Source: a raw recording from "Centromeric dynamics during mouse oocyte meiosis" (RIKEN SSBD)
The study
A collection of confocal time-lapses of mouse oocytes in meiosis, concerned with SUMO, PIAS ligases, Sgo2 and PP2A at centromeres, and with centromeric cohesion. Matching movies use a fusion with either a cleavable or a non-cleavable (nc) Rec8 fragment, as judged from their names.

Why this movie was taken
It is one of several recordings of the cleavable version and was not chosen for what it shows, so it may be uneventful. The oocyte expresses mNeonGreen-PIAS(dn)-Rec8f-CENP-C, dominant-negative PIAS tethered to kinetochores. Left: fluorescence, a maximum projection of 10 planes 2.6 µm apart; green is the fusion, magenta is H2B-mCherry (chromosomes). Right: transmitted light, middle plane only. Field 30 µm, 0.119 µm per pixel; 147 frames about 6.02 min apart, 0 to 879 min. The stage at the first frame is not recorded. Depth is lost in the projection. Images are smoothed, gamma 0.8, with one fixed contrast per channel, so a weak channel may show mostly background; bleaching is uncorrected. Jumps of the whole field are probably the microscope re-centring. Four frames are missing and black.

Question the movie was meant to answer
In an oocyte carrying this tethered fusion, how do the chromosomes behave over time, and where and when, if at all, is the green signal seen?

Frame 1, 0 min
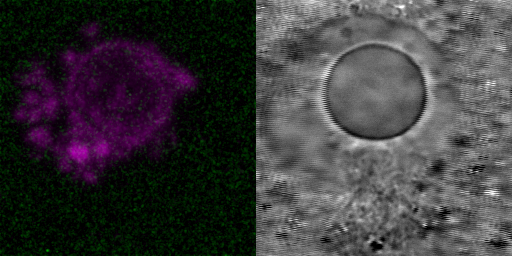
The oocyte is still in prophase I, with its germinal vesicle apparently intact and its chromosomes not yet individualised. The large, smooth sphere in transmitted light is the nucleolus, about 12 µm across, lying in the clearer nucleoplasm and surrounded by granular cytoplasm. H2B-mCherry marks diffuse chromatin wrapped around the nucleolus as an incomplete shell, with clumps to one side; the two brightest patches are probably clustered pericentromeric heterochromatin. This perinucleolar arrangement is typical of fully grown mouse oocytes that are competent to resume meiosis, though whether this one has been released from arrest cannot be told from one frame.

On resumption, the envelope breaks down, bivalents condense and a spindle aligns them. Separase then cleaves Rec8 along the arms at anaphase I, while Sgo2–PP2A protects centromeric Rec8 so that sister chromatids stay paired until meiosis II.

The fusion should place dominant-negative PIAS at kinetochores through CENP-C, to disturb SUMO ligase function there. If its Rec8 fragment is cut by separase, as the design suggests, the mNeonGreen-PIAS part should leave kinetochores around anaphase I. For now there are no centromeric foci, and the faint mNeonGreen signal is lower over the nucleus than over the cytoplasm. The fusion is therefore scarce and probably kept out of the nucleus, although cytoplasmic autofluorescence would give the same pattern.

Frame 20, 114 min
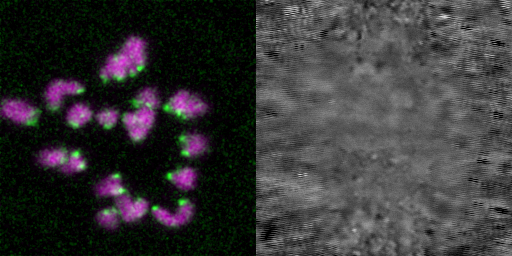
The oocyte has resumed meiosis and reached prometaphase I. The germinal vesicle is intact at 24 min; by 30 min the nucleolus is shrinking and chromatin is condensing into threads, yet mNeonGreen is still low over the nucleus. By 36 min the large nucleolus is gone and kinetochore foci appear, so the envelope probably breaks down between 30 and 36 min, presumably driven by CDK1. Chromatin tightens into a cluster by 60 min, and from 78 min it resolves into separate bodies, mostly bivalents, with some still overlapping in projection.

The foci and a weaker haze over the chromosomes brighten to a peak at about 66 min. So fast a rise straight after breakdown favours cytoplasmic fusion gaining access to centromeres, with continuing translation adding to it. By 114 min the chromosome-bound signal has already fallen by about a third, the haze most and the foci least, while foci mark bivalent edges and tips, as expected for CENP-C targeting to kinetochores. Homologues are still joined, so separase is an unlikely cause; bleaching or turnover could explain the fall.

The bivalents now form a loose ring, with many foci facing inward. This resembles the prometaphase belt known in mouse oocytes, in which chromosomes move along the surface of a spherical spindle to its future equator (PMC12457643), though the spindle is unlabelled here.

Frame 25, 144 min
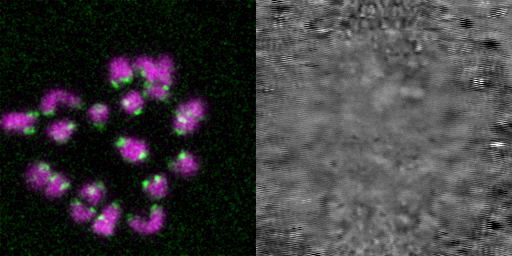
The oocyte is still in prometaphase I: its bivalents keep shifting and turning without gathering onto a plate. The loose ring persists and its crowded parts open up, so that bodies overlapping at 114 min become easier to tell apart. One bivalent separates from a neighbouring clump by about 126 min and then lies alone inside the ring. At 144 min it carries mNeonGreen foci at opposite ends, which could reflect its kinetochores being drawn towards opposite sides. This is not proof of biorientation, because the foci are not clearly opposed in every frame and the microtubules are unseen.

Many other bivalents still hold both foci on the side facing the ring's interior, and a curved one keeps a focus near each tip. These small rotations probably reflect microtubules and motors acting on kinetochores and arms before stable end-on attachment, which is known to develop slowly in mouse oocytes.

The fusion stays focal at kinetochores, but its signal on the chromosomes keeps falling, to little more than half of the peak near 66 min. The haze over chromatin fades faster than the foci, and H2B does not fade. Homologues stay joined, so this loss is better explained by bleaching, turnover or release of loosely bound fusion than by separase activity.

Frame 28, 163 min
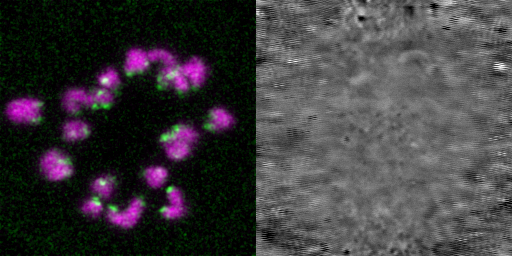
The oocyte remains in prometaphase I, and its bivalents now line an open ring, with the middle cleared. The lone bivalent inside the ring drifts towards one side from 151 min and overlaps a ring neighbour by 163 min. Its opposed mNeonGreen foci are already lost as a clear pair at 151 min, so its arrangement at 144 min was probably a passing orientation or a partial, unstable attachment rather than settled biorientation.

Around much of the ring, foci still face inward while H2B-marked arms lie outward; two curved bivalents on one side point their tips, with foci, towards the interior. That fits kinetochores contacting the surface of a central microtubule mass while motors on the arms push chromatin away, as proposed for the prometaphase belt in other mouse oocytes. Here the microtubules are inferred.

Individual foci brighten and fade as bivalents turn, on top of the slow general fading of the fusion, whose brightest foci are now about a third below their peak. Homologues remain joined, so separase activity is still not evident.

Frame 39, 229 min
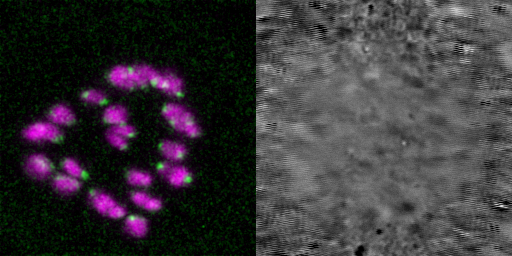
The oocyte is still in prometaphase I, but its bivalents may be starting to exchange inward-facing kinetochores for stretched, two-sided attachments. Until about 205 min the ring is open and many mNeonGreen foci still face its interior, with a curved bivalent pointing both tips inward. By 217 min several bivalents on one side carry foci at opposite ends, and at 229 min many are elongated along a similar oblique direction, including a small one across the ring with a focus near each end.

A shared direction, unlike the single passing case at 144 min, would fit a spindle becoming bipolar and pulling homologous kinetochores apart, although spindle poles are unseen and projection could mimic some pairs. There is no plate: the ring is more compact by 229 min, about 18 µm across where it was up to 24 µm at 163 min, but bivalents still enter its interior, so the cleared middle noted at 163 min is not permanent.

The fusion goes on fading as a whole: the brightest foci have little more than half of their peak intensity, and the total on chromosomes is down to about a third. They still mark kinetochores clearly. Homologues stay joined, so neither channel indicates separase cutting, and a fall this large before anaphase will make any later loss harder to assign to cleavage.

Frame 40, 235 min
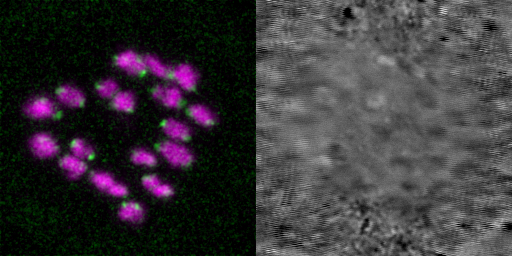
Most bivalents now seem to be stretched along one shared oblique axis, which strengthens the case for a bipolar spindle drawing homologous kinetochores towards opposite poles. Several carry mNeonGreen foci at opposite ends: one at the ring's upper left that had no such clear pair at 229 min, the small one at the lower left, where a second focus is now distinct, and the neighbours along the right side. That so many bivalents agree within about 6 min makes chance turning less likely, though the poles and microtubules remain unseen.

The change is incomplete. The lowest bivalent still has two foci on the side facing the ring's interior, and one at the far left shows a clear focus at only one end. The curved bivalent inside the ring has lost that shape; it has probably turned or moved outward, but the crowded upper bodies rearrange too much between frames to follow it.

The bivalents are not yet gathered on a plate. Foci persist and homologues stay joined, so neither separase activity nor anaphase I is evident.

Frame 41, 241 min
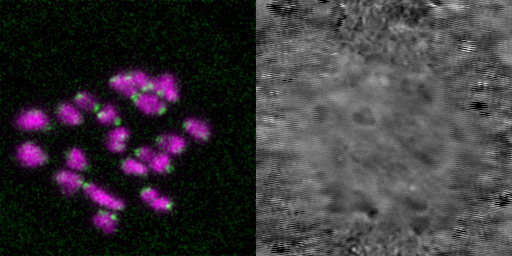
The oocyte remains in prometaphase I, with more bivalents apparently stretched between opposite sides while others stay unsettled. Two small neighbours at the ring's upper left each carry mNeonGreen foci at both ends, some just beyond the H2B-marked body. That would fit kinetochores pulled outward under tension. A larger bivalent below the crowded upper group and the elongated one at the lower right also have opposed foci along the same oblique axis, so the shared direction persists.

The small bivalent at the lower left has lost the clear pair it showed at 235 min, which suggests an unstable attachment or rotation in depth. The lowest one still holds two foci on one side as it slips beneath its elongated neighbour. Another now sits well inside the ring with two pale foci along one flank. Correction of attachments is therefore probably still under way.

The ring is breaking up but no plate has formed. Focal fusion remains and homologues stay joined, giving no sign of separase activity.

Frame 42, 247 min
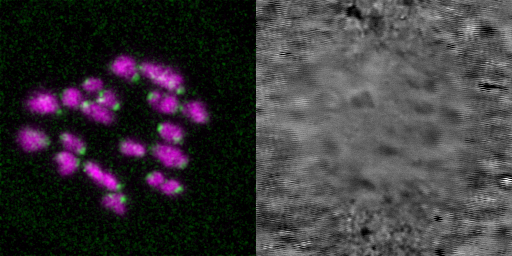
Bipolar stretching now seems to include more bivalents, but the oocyte stays in prometaphase I and is not yet gathering them on a plate. The small bivalent at the lower left, which had lost its clear pair at 241 min, is elongated again with mNeonGreen foci near both ends, though the upper one is paler. Its long neighbour, the two small bivalents at the upper left and several along the right side also carry opposed foci along the shared oblique axis. That persistence favours sustained tension from a bipolar spindle over chance turning, although the spindle remains unseen.

The crowded upper group has spread along the rim, and the bivalent with two pale foci along one flank has probably turned and moved outward, leaving the interior clearer. The ring is therefore being rearranged rather than steadily breaking up, as I suggested at 241 min. The lowest bivalent and the two at the far left still lack a clear opposed pair, so attachment remains uneven. Focal fusion persists, and homologues stay joined.

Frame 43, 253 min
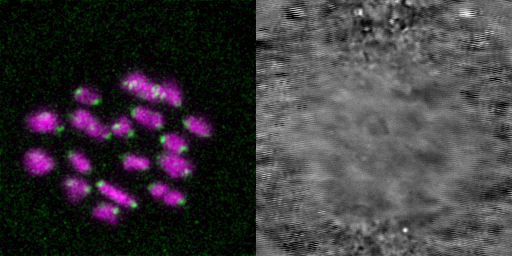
The oocyte is still in prometaphase I, and bivalent stretching along the shared oblique axis has spread into the previously crowded upper-left group. These bodies have moved apart. One small bivalent there now stands clear with an mNeonGreen focus at each end, another beside the interior also carries an opposed pair, and a long body between them has a bright focus at one tip and a faint one at the other, though it could be two bivalents overlapping. Bipolar pulling on homologous kinetochores probably explains this, and one lower-left bivalent that lacked a clear pair now shows foci on both sides.

Attachment remains uneven: the small lower-left bivalent has lost its bright lower focus, and the far-left pair and the lowest bivalent still lack opposed foci. Two upper bivalents overlap, so their several foci cannot be assigned.

The ring is less distinct as bivalents spread across its interior, but they remain scattered along the stretching axis rather than on a plate. The fusion persists at kinetochores, and no homologues are seen to separate.

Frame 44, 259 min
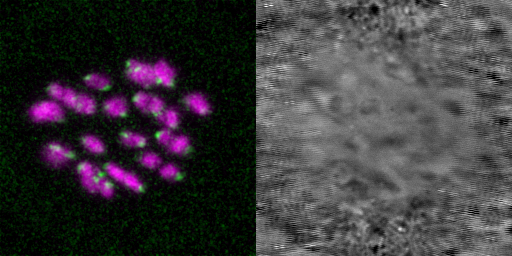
The oocyte is still in prometaphase I, and bipolar pulling is probably continuing along the shared oblique axis, though settling of attachments remains incomplete. The small bivalent inside the field, whose ends were only faintly marked at 253 min, now carries clear mNeonGreen foci at both ends. The long lower bivalent and the small upper-left one keep their opposed pairs. The lower far-left bivalent now shows two foci, but along its inward flank, which suggests rotation or incomplete attachment. Its upper neighbour has lost its obvious edge focus, while the lowest bivalent has moved against its lower-left neighbour.

At the lower right, a two-lobed body with a focus at each outer end has become two bodies with a dark gap, each keeping mainly its outer focus. This could be a bivalent coming apart early or strongly stretched at a chiasma, or two small bivalents separating from overlap; one frame cannot decide. There is no coordinated anaphase.

The group is slightly more compact, but no plate has formed. Fusion persists at many kinetochores, giving no sign of widespread separase cutting.

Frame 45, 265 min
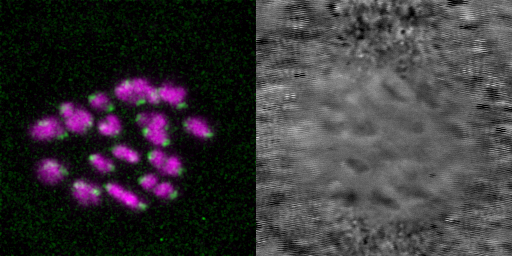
The oocyte remains in prometaphase I, and bipolar tension on its bivalents probably continues to fluctuate as attachments are tested. At the lower right, the two bodies that showed a dark gap at 259 min have drawn back together, each still with an mNeonGreen focus at its outer end. This favours a single bivalent stretched and then relaxed around a chiasma, and argues against the early separation I raised then, although two small neighbours cannot be fully excluded.

The upper far-left bivalent now has foci on opposite sides along the shared oblique axis, and the small one inside the lower left has regained a clear pair. Its inner neighbour's foci have become faint, while the lower far-left bivalent is rounder and still holds its foci on the upper and inward sides. The lowest two bivalents now overlap almost completely, so their attachments cannot be judged.

No plate has formed. The fusion stays at kinetochores, with no sign of anaphase I.

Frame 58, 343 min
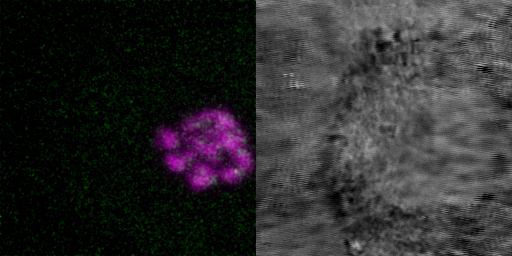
The oocyte has gone through anaphase I. Until 319 min the bivalents crowd together, into a group roughly 15 µm across, but they stay staggered along their stretching axis instead of forming a tight plate. At 325 min the group has begun to lengthen and break into more, smaller bodies, with one chromosome well ahead of the rest, so homologues are probably just parting. By 331 min two sets lie about 20 µm apart, along roughly the earlier stretching axis. This synchronous split is presumably triggered by APC/C activating separase, which cuts arm Rec8. By 343 min the set left in view has compacted, and its partner has moved out of the field.

The mNeonGreen foci had already dimmed to less than half of their peak by 319 min. They dim by about half again by 343 min, to pale traces, as the sets race apart and are partly lost from view. Separase releasing PIAS(dn) from CENP-C would fit this second step, but so would changed depth, rapid movement and the fading already under way, so the timing alone does not show cleavage.

Anaphase comes about 290 min after envelope breakdown. In other mouse oocytes congression and metaphase I together take about eight hours (PMC6680117), so this is early, perhaps because the checkpoint was satisfied or weakened prematurely. Blaming the fusion would need controls.

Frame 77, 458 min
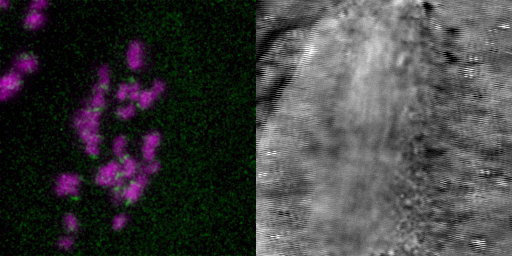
The oocyte has passed from meiosis I into meiosis II, but its chromosomes are scattered along the spindle instead of forming a metaphase II plate. The retained set packs into a dense mass at 361–397 min, with no nucleolus or interphase-like nucleus visible, then loosens from 409 min and breaks into separate bodies by 440 min. At 458 min these extend for more than 20 µm along a clear, faintly striated zone, probably the second spindle. Chromosomes beyond the dark cell boundary are probably in the first polar body.

This timing and scatter resemble normal prometaphase II: in other mouse oocytes chromosomes individualise about 80 min after anaphase I and can lie up to 15 µm from the group's centre (PMC6680117). Some of the isolated bodies are very small, so a few sisters could already have separated, but the projection cannot distinguish single chromatids from pairs.

The mNeonGreen foci recover as the set packs. They line mainly one rim at 361–379 min, away from the later polar body, as expected for pole-leading kinetochores, and by 385 min they are about as bright as just before anaphase. They weaken again as the mass opens, but remain beside chromosomes at 458 min. Crowding of kinetochores probably causes part of this rise, and new fusion may have bound. The dip at 331–343 min was thus largely temporary, and does not show that most fusion was cut from kinetochores.

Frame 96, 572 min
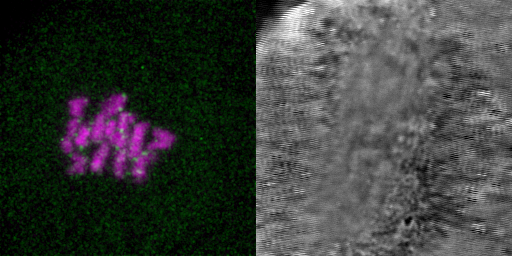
The oocyte has gathered its chromosomes towards a metaphase II arrangement. Most come together quickly: the group that spanned much of the spindle at 458 min is already shortened by 476 min. By 494 min only a few lie apart, and these join more slowly, with one still outside the main mass at 536 min. Microtubule motors and corrected kinetochore attachments probably drive this congression, along the clear, granule-poor zone that suggests the spindle.

By 572 min many H2B-marked rods lie side by side, roughly along that zone, with several weak mNeonGreen foci within the band rather than at its outer ends. This fits sister chromatids joined at telocentric centromeres with their arms extending poleward, so the scatter at 458 min was more likely ordinary congression than widespread premature separation. Some loose chromatids cannot be excluded.

The band is still thick and uneven, not a tight plate. The fusion remains at kinetochores without clear recovery, and no second anaphase is seen.

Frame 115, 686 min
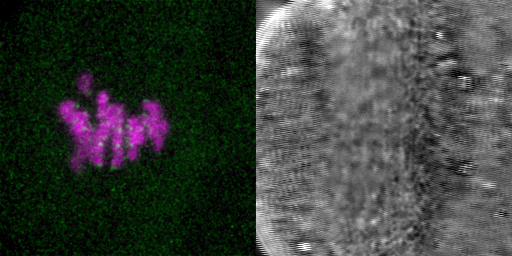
The oocyte holds most of its chromosomes in a thick metaphase II band but cannot keep them all there. A body already stands off one face at 578 min, and from 596 min a small one stays outside that face in almost every frame, with shorter departures on the other. It drifts to about 10 µm from the band's centre by 608 min, comes back to about 6 µm at 614 min, and moves out to 12 µm by 638 min along the faintly striated spindle zone. A second body joins it, the two lying side by side at 650–662 min as they move back. One is lost to view near the band by 668 min, while the other waits close to it until 686 min.

This back-and-forth fits unstable attachments being corrected, not anaphase II. In other mouse oocytes metaphase II centromeres stay within about 2 µm of the equator (PMC6680117), so excursions this long are unusual. Each small outlier holds roughly 2–4% of the H2B signal, where an average sister pair should hold 5%, and some carry an mNeonGreen focus on the end facing the band. They could be single chromatids freed by weakened centromeric cohesion, though the smallest sister pairs would look similar. This weakens my 572 min preference for ordinary congression over premature separation.

The fusion remains weakly focal at kinetochores, many within the band, without sustained recovery or further loss.

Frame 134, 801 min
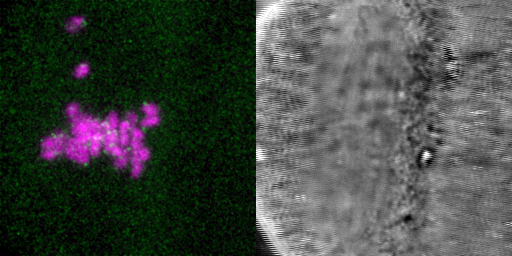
The oocyte remains in metaphase II, and its chromosome alignment is still unstable, with small bodies held outside the band toward both ends of the striated spindle zone. One stays off the same face in every frame from 704 to 801 min, swinging between about 5 and 12 µm from the band's centre. A second body leaves the opposite face, seen at 722 min and again from 740 min, when it moves out to about 10 µm by 753 min, starts back by 759 min and is no longer seen by 765 min; it probably rejoined or changed depth. By 801 min two sit on the first side, about 8 and 13 µm out. A two-lobed body also stands apart between 783 and 795 min and is back against the band's edge by 801 min.

The most distant bodies are compact, each with about 2–4% of the H2B signal, and some carry only one clear mNeonGreen focus. That would suit single chromatids, which lack a sister to balance pulling from both poles; small misaligned sister pairs remain possible. Weakened centromeric cohesion is therefore somewhat more plausible, but mostly for a few chromosomes: most still hold together in an increasingly ragged band. No coordinated anaphase II occurs, and weak fusion foci persist at kinetochores.

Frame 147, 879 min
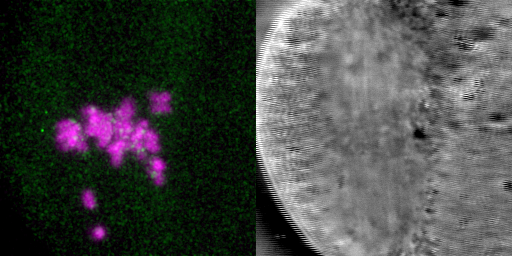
The oocyte ends the movie still in metaphase II, with small bodies returning to one face of an increasingly broken band and others leaving the opposite face. After 801 min the outliers go beyond the edge of view, but at 825 min two lie side by side about 14 µm from the band's centre. They then move back together, to about 12 µm at 831 min and 8 µm at 837 min, reaching the band's edge at 843 min and merging with it by 849 min. From 855 to 867 min small bodies string out from the opposite face, and by 879 min two stand about 8 and 12 µm away, pulled poleward along the clear spindle zone within minutes. These could be the same two passing through the band, or others.

Each outlier again holds only about 3% of the H2B signal, which fits single chromatids lacking a sister to balance tension, but their mNeonGreen foci are not clear enough to count. A lobed body that has drifted off the band's far edge holds about twice as much and could still be a sister pair. Loss stays piecemeal and partly reversible, so this is not anaphase II.

The fusion rose after envelope breakdown, faded by more than half before anaphase I, dipped and partly recovered around it, and persists weakly at kinetochores. Linking it to the misalignment requires the non-cleavable and other controls.

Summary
The oocyte resumed meiosis, dividing its homologues but not, as a set, its sister chromatids. At 0 min chromatin surrounded a nucleolus inside an intact germinal vesicle, which broke down between about 30 and 36 min, presumably through CDK1. By 114 min bivalents formed a loose ring, with many kinetochores facing inward. From about 217 min bivalents increasingly stretched along one shared axis with foci at opposite ends, probably as a bipolar spindle captured homologous kinetochores. Some lost and regained this arrangement, suggesting that attachments were being corrected.

Homologues began to part at about 325 min and were some 20 µm apart by 331 min, presumably because APC/C had released separase to cut arm Rec8, although no tight plate had formed. The retained chromosomes compacted (361–397 min), scattered along the second spindle by 458 min, and gathered into a thick band by 572 min. From 578 min a few small bodies stood outside this band, swinging out and back; two returned to it together at 825–849 min. By 879 min the band was ragged, with two bodies well outside its other face, but no coordinated anaphase II had occurred.

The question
The movie answers the descriptive question clearly, and the causal one not at all. No mNeonGreen foci are seen at 0 min, when the faint signal is lowest over the nucleus. They appear at 36 min, as the envelope goes, peak near 66 min, and mark kinetochores through meiosis I. They fade all the while: by 319 min the brightest foci have less than half of their peak intensity and the total on chromosomes is down to about a quarter, before homologues part. Foci dip again at 331–343 min, but by 385 min, with the set packed, they are about as bright as just before anaphase. Weak foci then persist to the end. Two other cleavable and three non-cleavable recordings also fade before anaphase I, and both kinds dip during it and brighten on packing. The fall therefore cannot be read as separase cleavage; bleaching, turnover, depth and crowding are not separated. The chromosomes form a ring, stretch, undergo anaphase I, then align poorly in meiosis II.

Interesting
1. Small bodies stay outside the metaphase II band, on both sides, up to 14 µm away (578–879 min), where centromeres of other mouse oocytes stay within about 2 µm (PMC6680117). Each holds roughly 2–4% of the H2B signal, less than an average sister pair, so they could be chromatids separated early through weak centromeric cohesion. The excursions are clear; their identity is uncertain. Two non-cleavable oocytes also show outlying bodies in meiosis II, so cleavage of the tether is not needed. Chromosome spreads with kinetochore counts, plus Rec8 and Sgo2 staining, would distinguish chromatids from misaligned sister pairs.

2. Anaphase I begins about 290 min after envelope breakdown, with bivalents stretched but staggered (319–325 min). Two other cleavable oocytes divide at about 300–320 min and three non-cleavable ones at about 330–410 min, which is too few to claim a difference. The checkpoint may have been satisfied without full alignment, or weakened. Mad2 and securin imaging alongside uninjected oocytes would test this.

3. Kinetochore foci survive anaphase I. The fusion may mostly escape cutting, perhaps shielded by Sgo2–PP2A, or new fusion may have bound; this is a guess. A photoconvertible tag switched before anaphase would separate old from new protein, and calibrated measurement against the non-cleavable version or separase inhibition would test whether any of the drop requires cleavage.

